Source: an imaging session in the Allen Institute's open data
# At the top of visual cortex, different kinds of scene favour different cells, even an empty one

When the screen in front of this mouse went blank, most neurons in the uppermost part of its primary visual cortex were nearly silent, as they were for most of the hour. Nine stood out. They switched on over a few seconds, stayed on for most of five minutes, and produced two thirds of the calcium signal among 406 cells. When pictures returned, they stopped.

These nine are the extreme case of a pattern that ran through the whole hour. Each time the kind of stimulus changed, activity passed to another small group of neurons. A grating in a small patch and the same grating across the whole screen favoured largely different cells. So did photographs and a movie. No single stimulus drove more than about half of the detected cells, yet 87% responded to something.

## The tissue and the experiment

Primary visual cortex (V1) receives signals from the eye by way of the thalamus. Its outermost layer, layer 1, is mostly axons and dendrites. Directly beneath lie the first pyramidal cells of layer 2. They combine input rising from deeper layers with input from their neighbours and from other brain regions, and they send the result on to other cortical areas.

This session from the Allen Institute's V1 Deep Dive project straddles that border. Two-photon imaging covered six planes, 50 to 130 µm deep, about six times a second, in a 102-day-old female mouse. The calcium indicator GCaMP6s was expressed under the Camk2a promoter, which targets excitatory neurons. With cells seen in more than one plane counted once, there were 406, though neurons that never fired are likely to have been missed. Only 13 lay in the top two planes, against 153 in the deepest. "Activity" below means calcium transients, an indirect measure that favours bursts of firing, expressed as the percentage rise in fluorescence (ΔF/F).

The mouse had no task. It was head-fixed and free to run, which it did 46% of the time, typically at 27 cm/s. It saw drifting gratings, either full-screen or in a patch, and sparse bright and dark spots. It also saw 118 photographs flashed at about three per second, a short loop of 12 of those photographs, a two-minute movie and a blank screen. Responses rose about 0.2 s after a grating appeared. All measurements below come from this one session.

## 1. Changing the kind of stimulus changes which cells are active

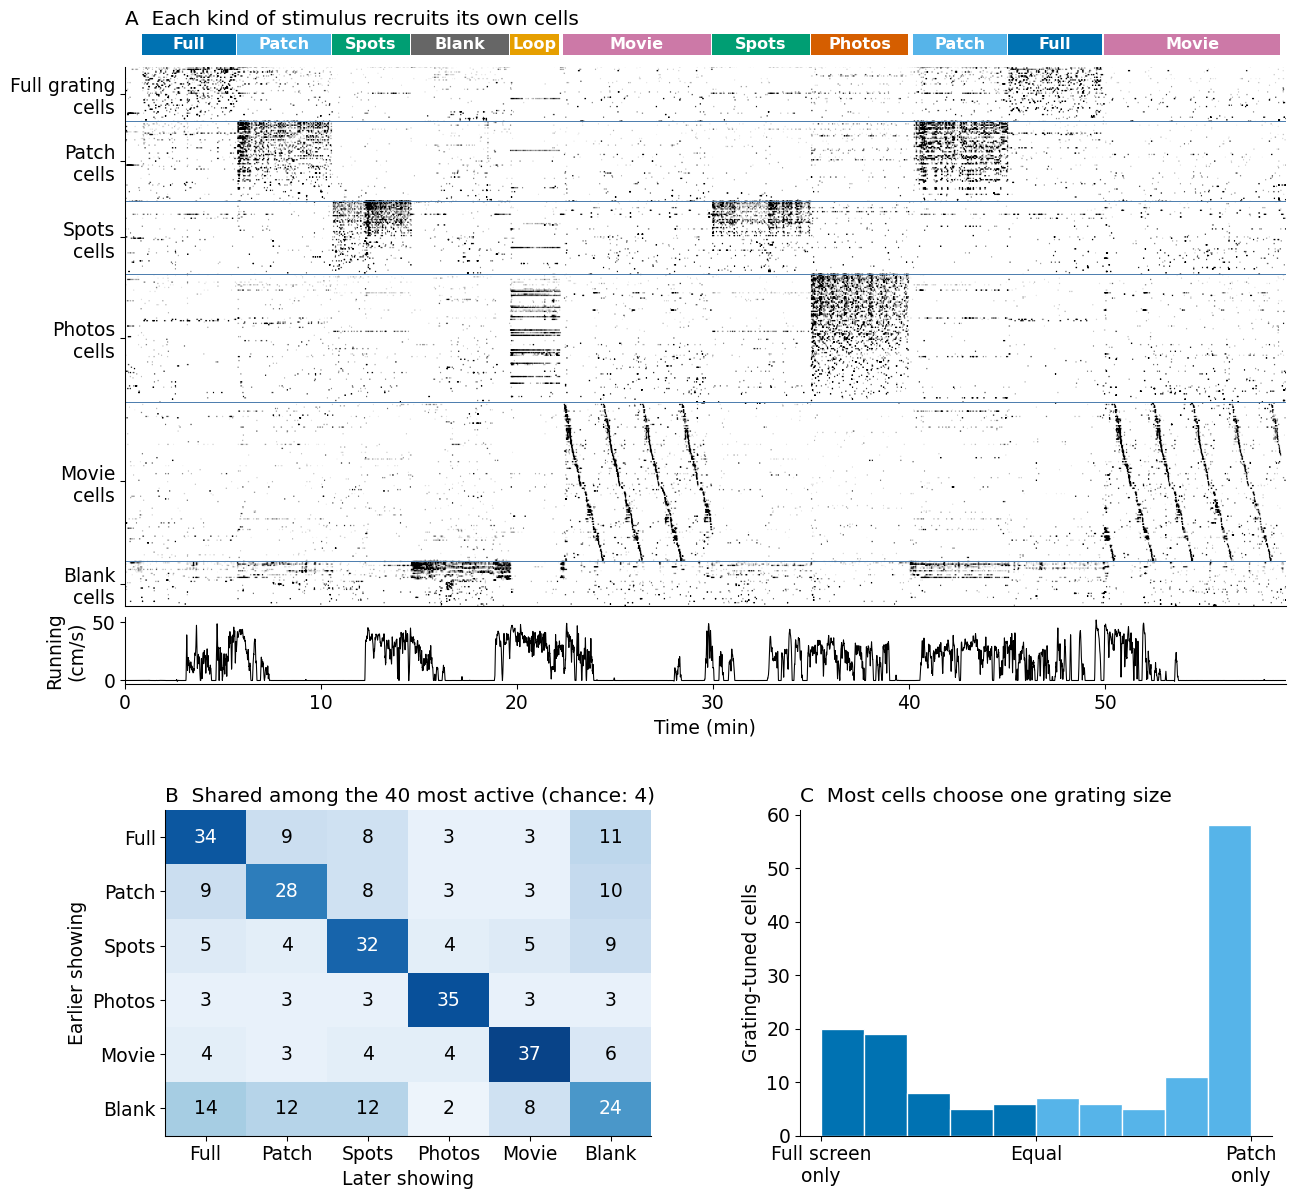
The movie reliably drove 50% of the cells, the photographs 30%, the grating patch 27%, full-screen gratings 20% and the spots 12%. Most of the work fell to far fewer. For gratings, spots or photographs, just 12 to 20 cells supplied half of all activity. For the movie it took 40.

Panel A shows every cell as a row, grouped by the kind of stimulus it favoured on the earlier showing. The groups reappear on the later showing, up to 44 minutes afterwards. The 118 photographs and the blank screen had only one block each, so their two showings are the halves of that block. In all, 72% of cells kept their favourite among the six kinds, where chance would give 20%. The typical cell spent 73% of its later activity on that favourite. Of the 40 cells most active for a given pattern, 28 to 37 were in the top 40 again on its later showing. Two different patterns shared only 3 to 9, against a chance level of 4 (panel B). The blank screen was less distinct, sharing 9 to 14 cells with gratings and spots, which themselves include stretches of empty grey.

Slow drift cannot make groups vanish and return on cue. Nor does running explain them: during running alone, 76% of cells kept their favourite. The groups were intermingled in the tissue, and close neighbours shared a favourite no more often than any other pair.

Even cells that looked at the same place divided the work. Fifty cells had receptive fields that the spots could map, 29 preferring dark and 21 bright. These fields clustered where the grating patch was shown, yet only about one in five of these cells was tuned to the patch, no more than in the population at large.

Other work has found that responsiveness to gratings is lowest at the top of layer 2 and nearly doubles by layer 4 (O'Herron et al., 2020, eNeuro). This session suggests that many superficial cells that ignore gratings are waiting for something else. A likely mechanism is a high firing threshold under strong shared inhibition, so that only the few best-matched cells fire. Overlap near chance fits that simple account and does not require the groups to inhibit one another.

## 2. Nine cells fire when the screen is empty

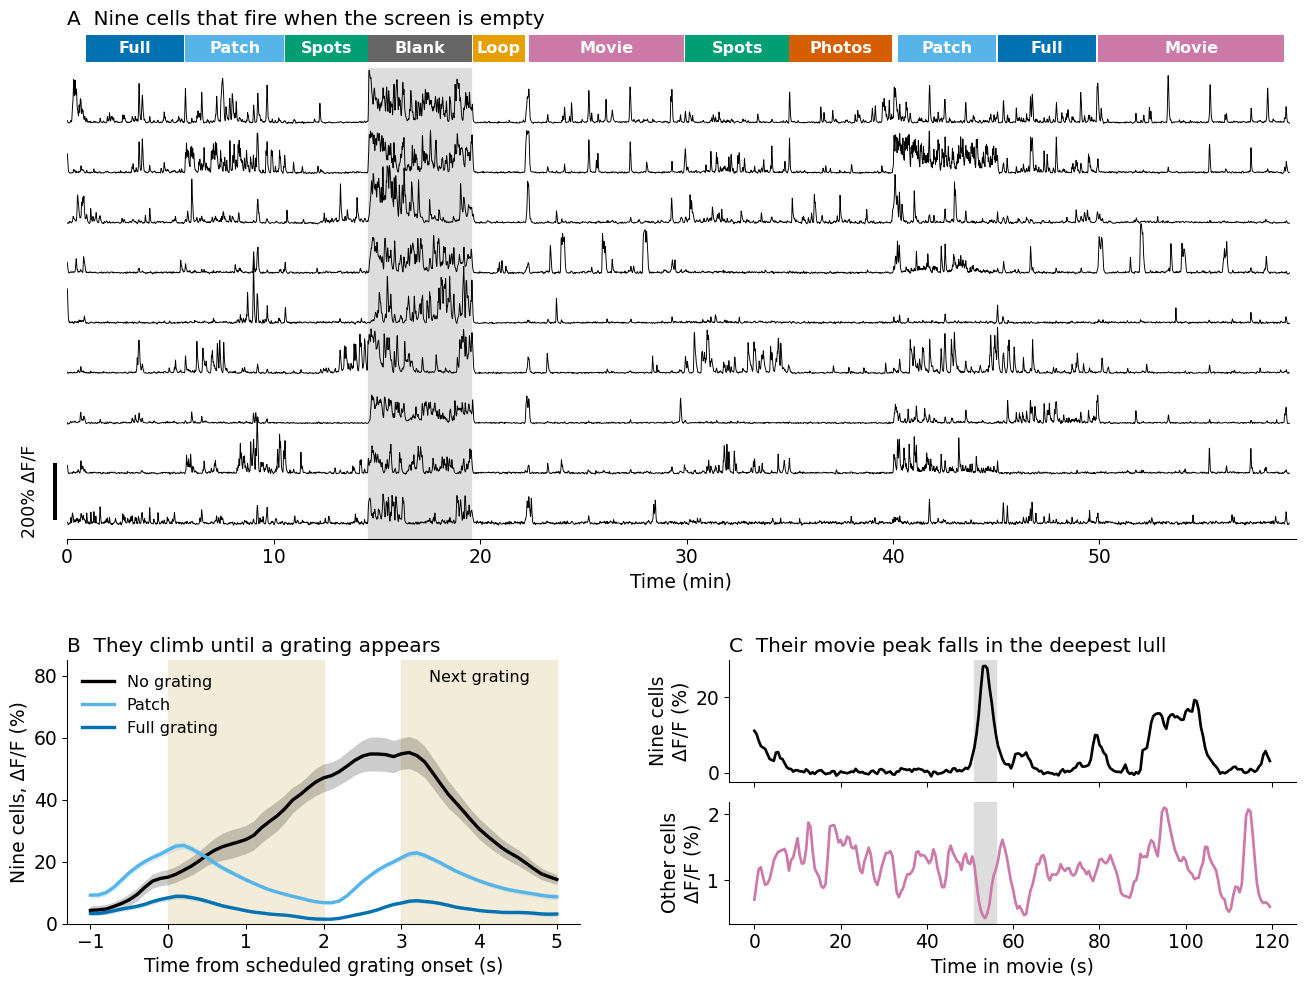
Among the cells that favoured the blank screen, nine stood far above the rest (panel A). They were active for 85% of the blank period, against 3% for the other cells. They make up 2% of the population and produced 66% of its calcium signal. Their transients were unusually large, so their share of the time that cells spent active was smaller, about a third. Because of them, the mean signal across all cells was higher on the blank screen than during the movie.

Their fluorescence averaged 50% above baseline on the blank screen. It fell to 16% during the patch blocks, about 6% during spots or full-screen gratings, 4% during the movie and 2% during photographs. After a stimulus block ended, they took 2 to 5 s to reach half their peak. When pictures resumed, their signal halved in about 1 s at two of three transitions, roughly as fast as the indicator can fade.

Shorter gaps also released them. In two pauses of 12 and 15 s between blocks they produced 74% and 81% of all activity. The mouse ran through one pause and sat through the other. On the 16 trials when a grating was left out, they climbed to 45%, compared with 12% on patch trials and 3% on full-screen trials (panel B). All nine showed this. The climb began as soon as the previous grating ended, so it needs no expectation of the missing one.

An empty screen did not always drive them equally. Running roughly doubled their activity on the blank screen, from 35% to 70%, but did not release them during photographs. In the 45 s before the first grating, with the mouse still and the screen apparently grey, they averaged only 17%, and they were similarly weak after the last movie. Their firing may therefore depend on recent stimulation as well as on arousal.

One moment of the movie also brought them on. On seven of eight repeats the group, led by two of its cells, fired about 54 s in, just when the other cells were least active (panel C). Over the whole movie, however, their activity was barely related to that of the others (correlation −0.13). A later response, mostly from one of the nine, came while the rest of the population was busy.

The long blank screen was probably brighter than the usual grey, since the pupil narrowed and a little stray light entered the image. But the nine also fired in the ordinary grey pauses, and their signal was about ten times larger than the stray light.

Such "suppressed-by-contrast" neurons are known to make up 1–5% of cells in studies of the visual system. In mouse V1, inhibitory VIP interneurons are a major source of them, and layer 2/3 also holds many pyramidal cells that prefer low contrast (Millman et al., 2020, eLife). The surprise here is how much of the blank-screen signal they supply in a population labelled as excitatory. Even when quiet, eight of the nine ranked in the brightest tenth of cells relative to their surroundings, which enlarges their signals and hints at a distinct type. They could be unusual pyramidal cells or a few interneurons that picked up the label, and one may be only a dendrite. My guess is that they receive steady excitation, which is masked whenever a pattern recruits local inhibition. They could also inherit the suppression from the retina and thalamus.

## 3. Photographs and the movie use different cells

Both stimuli are natural scenes, so one might expect them to share neurons. Only 44 cells responded to both, fewer than the 61 expected if the two responses were independent.

Narrow tuning for picture content does not explain this well. Two entirely different sets of photographs shared 23 of their 40 most active cells. Photographs and equally long stretches of the movie shared, on average, only 2. The photograph cells therefore had something in common beyond any one picture. They were also stable: of 39 cells driven by the short loop, 33 responded in the long photograph series a quarter of an hour later.

Movie cells worked differently. Each fired in its own brief slot, typically spending 3 s of the two minutes above half its peak, which draws the diagonal lines in the first figure. Their time courses repeated almost exactly half an hour later (median correlation 0.93). Different stretches of the movie shared only about 7 of their top 40 cells.

A plausible reading is that one set of cells favours abrupt changes of the whole image, while another needs a feature to move or persist. That is a guess, because the two stimuli may also differ in contrast and fine detail. The below-chance overlap also deserves caution. Cells are easiest to detect when something activates them, which can make separate preferences look mutually exclusive.

## 4. A larger grating silences some cells and recruits others

The patch covered only part of the screen, yet it evoked 2.4 times as much activity as the full-screen grating. This is surround suppression, in which stimulation around a cell's receptive field weakens its response.

The suppression was far from uniform (first figure, panel C). Of 145 grating-tuned cells, 71 were at least three times more active for the patch. Another 46 were at least three times more active for the full screen. Only 28 lay between. These preferences held across blocks more than half an hour apart (correlation 0.77).

The two groups carried different information. Full-screen cells were sharply tuned to orientation, with a median selectivity of 0.81 on a scale from 0 to 1. Patch cells were broader, at 0.55. A preference for one size did not rule out a weaker response to the other. Forty-seven cells were tuned to both, about twice as many as chance would give, and 37 of them kept their preferred direction to within 30°.

Somatostatin interneurons are known to contribute to surround suppression in mouse V1 (Adesnik et al., 2012, Nature), and they may be what silences the patch cells here. Full-screen cells may need long contours, or their receptive fields may simply lie off the patch. Running has been reported to weaken surround suppression (Ayaz et al., 2013, Current Biology). With the two sizes used here it did not: the patch's advantage was 2.4-fold during running and 2.0-fold at rest.

## 5. Within seconds, the response to a loop shrinks to a small core

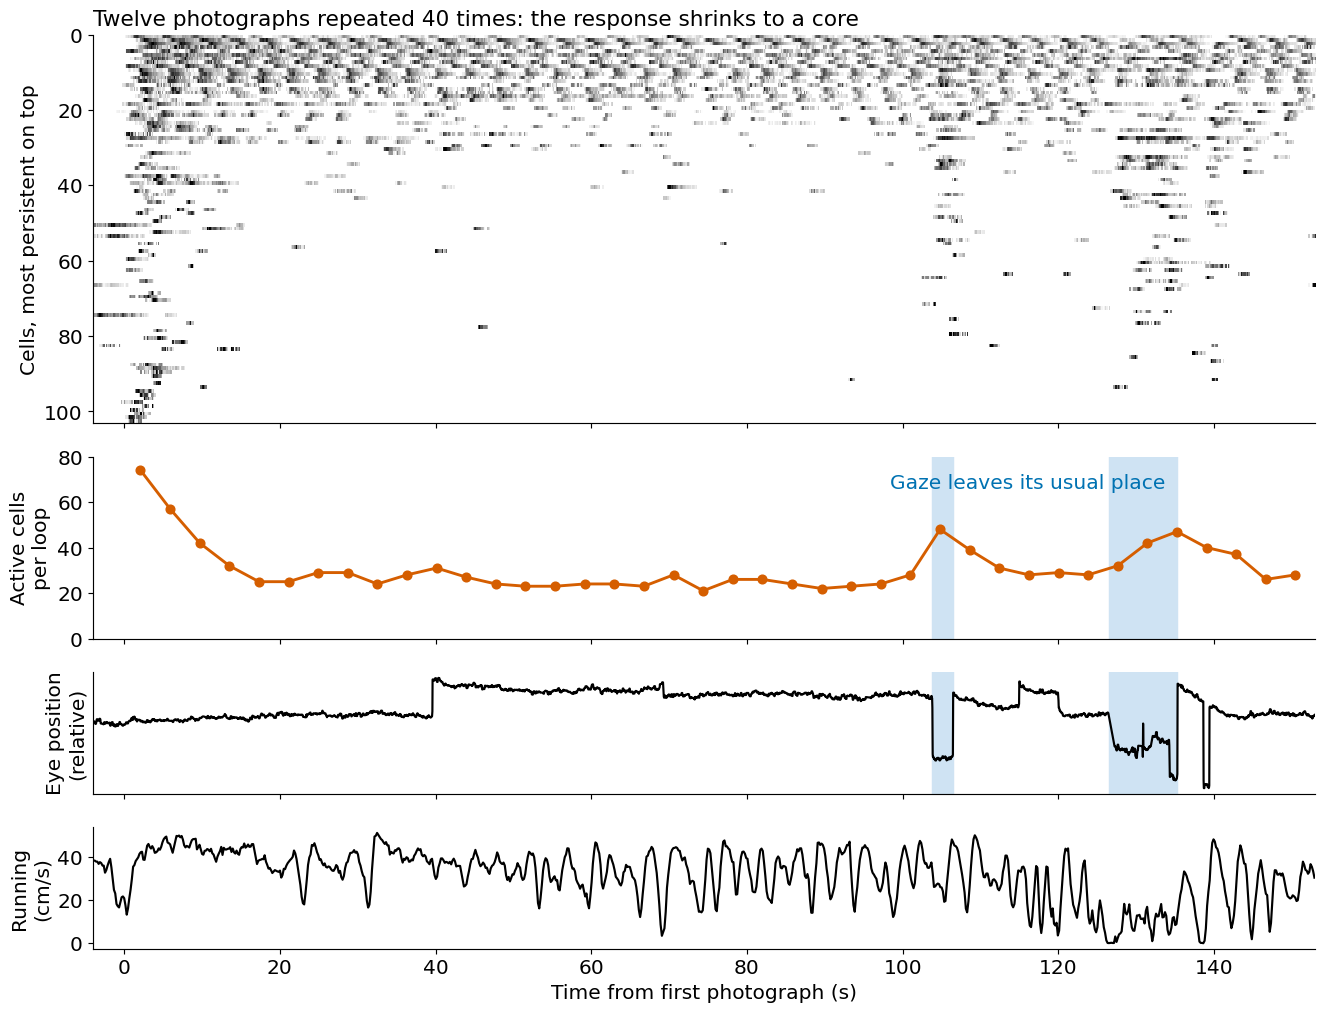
The loop of 12 photographs repeated every 3.8 s. On its first pass, 74 cells were active. By the fifth pass only 25 were, and the count stayed near that level for more than a minute. Total activity fell to 30% of its starting value, with a time constant of about 8 s. Arousal is an unlikely cause. The mouse ran at 35 cm/s on the first pass and 34 cm/s on the plateau, and its pupil diameter changed by 2%.

The loss was uneven. A core of 18 cells kept firing on almost every pass and retained more than half of its initial response. The other 56 early responders retained 6%. The core cells had responded about twice as strongly to begin with, so a general weakening of input may simply have dropped the others below threshold.

Much of the decline is general settling after a stimulus begins. The long series of photographs also lost about 40% of its activity during its first pass, before any picture had repeated. Both movie blocks likewise settled to roughly half their opening level before any frame recurred. Rapid repetition seems to add to this. The same 12 photographs evoked 1.6 times their plateau response when they were scattered through the long series.

Twice the gaze stayed well away from its usual position for several seconds, and both times activity rebounded to nearly double the plateau. In the first episode the number of active cells jumped to 48, with little change in running. In the second, the mouse was slowing down, which normally lowers responses. A smaller but lasting shift of gaze at 40 s brought little rebound. Repetition effects in monkey V1 are known to be specific to the stimulus (Peter et al., 2021, Cell Reports). Here a large eye movement may have shifted the pictures onto synapses that had not yet adapted. But two episodes are thin evidence, and gaze shifts also accompanied higher activity on the blank screen, so a non-visual signal may contribute.

A single preceding stimulus mattered much less. A grating in a similar direction one second earlier changed the next response by less than about 10%, in no consistent direction. Responses to photographs were more alike when the order of pictures was the same (correlation 0.37) than when it differed (0.26), but lingering calcium could account for that.

## 6. Running amplifies responses

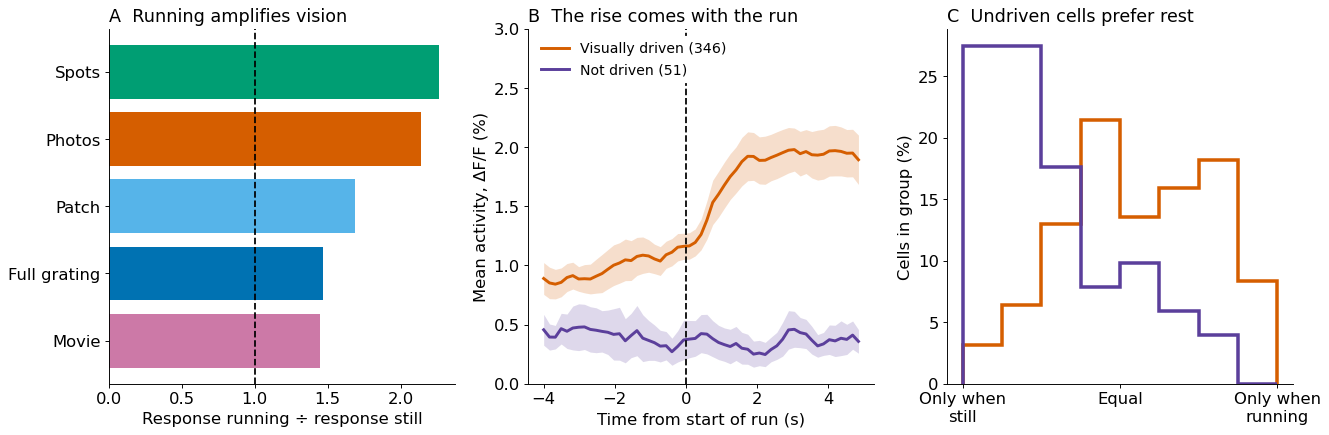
For the same kind of stimulus, responsive cells were more active during running. The gain was about 1.5-fold for the movie and full-screen gratings, 1.7-fold for the patch and 2.3-fold for spots (panel A). For photographs it was 2.1-fold, though that value is probably inflated because the mouse rested mainly late in the block, after responses had adapted.

Across 24 starts from rest, visually driven cells became about 70% more active 1 to 3 s into the run, and they rose in 23 of the 24 (panel B). Their slight upward drift before the start was not reliable once the stimulus on the screen was allowed for. The surrounding mesh of axons and dendrites did brighten in the last half second before 18 of the 24 starts, by about a fifth of its eventual rise. That small lead could reflect incoming arousal signals, or a shift of posture before the wheel turned.

Amplification by running is well established in mouse V1. It is commonly attributed to neuromodulators and to VIP interneurons that relieve pyramidal cells of inhibition. The timing here fits cells that receive a change of state from elsewhere, although the slow indicator could hide a brief lead.

## 7. Cells that respond to nothing lean towards rest

Leaving aside the nine blank-screen cells, 51 cells (13%) showed no reliable response to any stimulus. They were not silent. The typical one produced about 20 clear transients in the hour, roughly half as many as a visually driven cell.

They did not share in the running gain (panel C above). Over the hour, the driven cells together were 1.7 times as active during running as at rest, although more than four in ten of them leaned the other way. The undriven cells were only about half as active during running, and 41 of the 51 preferred rest. Weak signals alone do not explain it, because driven cells with equally faint signals split about evenly between running and rest.

Part of this difference reflects what was on the screen. The undriven cells were most active during the blank screen and the movie, when the mouse happened to rest most. Within the same stimulus block, running lowered their activity more modestly, to about 0.7 of its resting level. The drop was clearest during full-screen gratings and spots. It was absent on the blank screen and during the movie, and reversed during photographs.

These cells followed the depth of rest more than movement itself. They did not drop abruptly when a run began. After the mouse stopped they recovered slowly, and beyond 30 s of stillness they were nearly twice as active as in the first 10 s. Within rest, they were about 1.5 times as active when the pupil was small.

One possibility is that arousal raises excitation and inhibition together. A cell whose preferred stimulus is on the screen would gain, while a cell whose stimulus never appears would feel mainly the inhibition. If so, these may be ordinary visual neurons whose scene was not shown. The driven cells support this only in part: during stimuli that did not drive them, their running gain shrank to about 1.2-fold but did not turn into suppression.

## What this says about upper layer 2

In this patch of cortex, the identity of the active cells says far more about the kind of scene than the total amount of activity does. Small, stable, intermingled groups answer spots, patches, extended gratings, flashed pictures and moments of a movie, and one group marks the absence of pattern. The active group can thin within seconds of a new stimulus, and running strengthens it. Whether these groups are distinct cell types with distinct targets, or the tips of a continuous range of preferences, cannot be settled from one hour in one mouse.

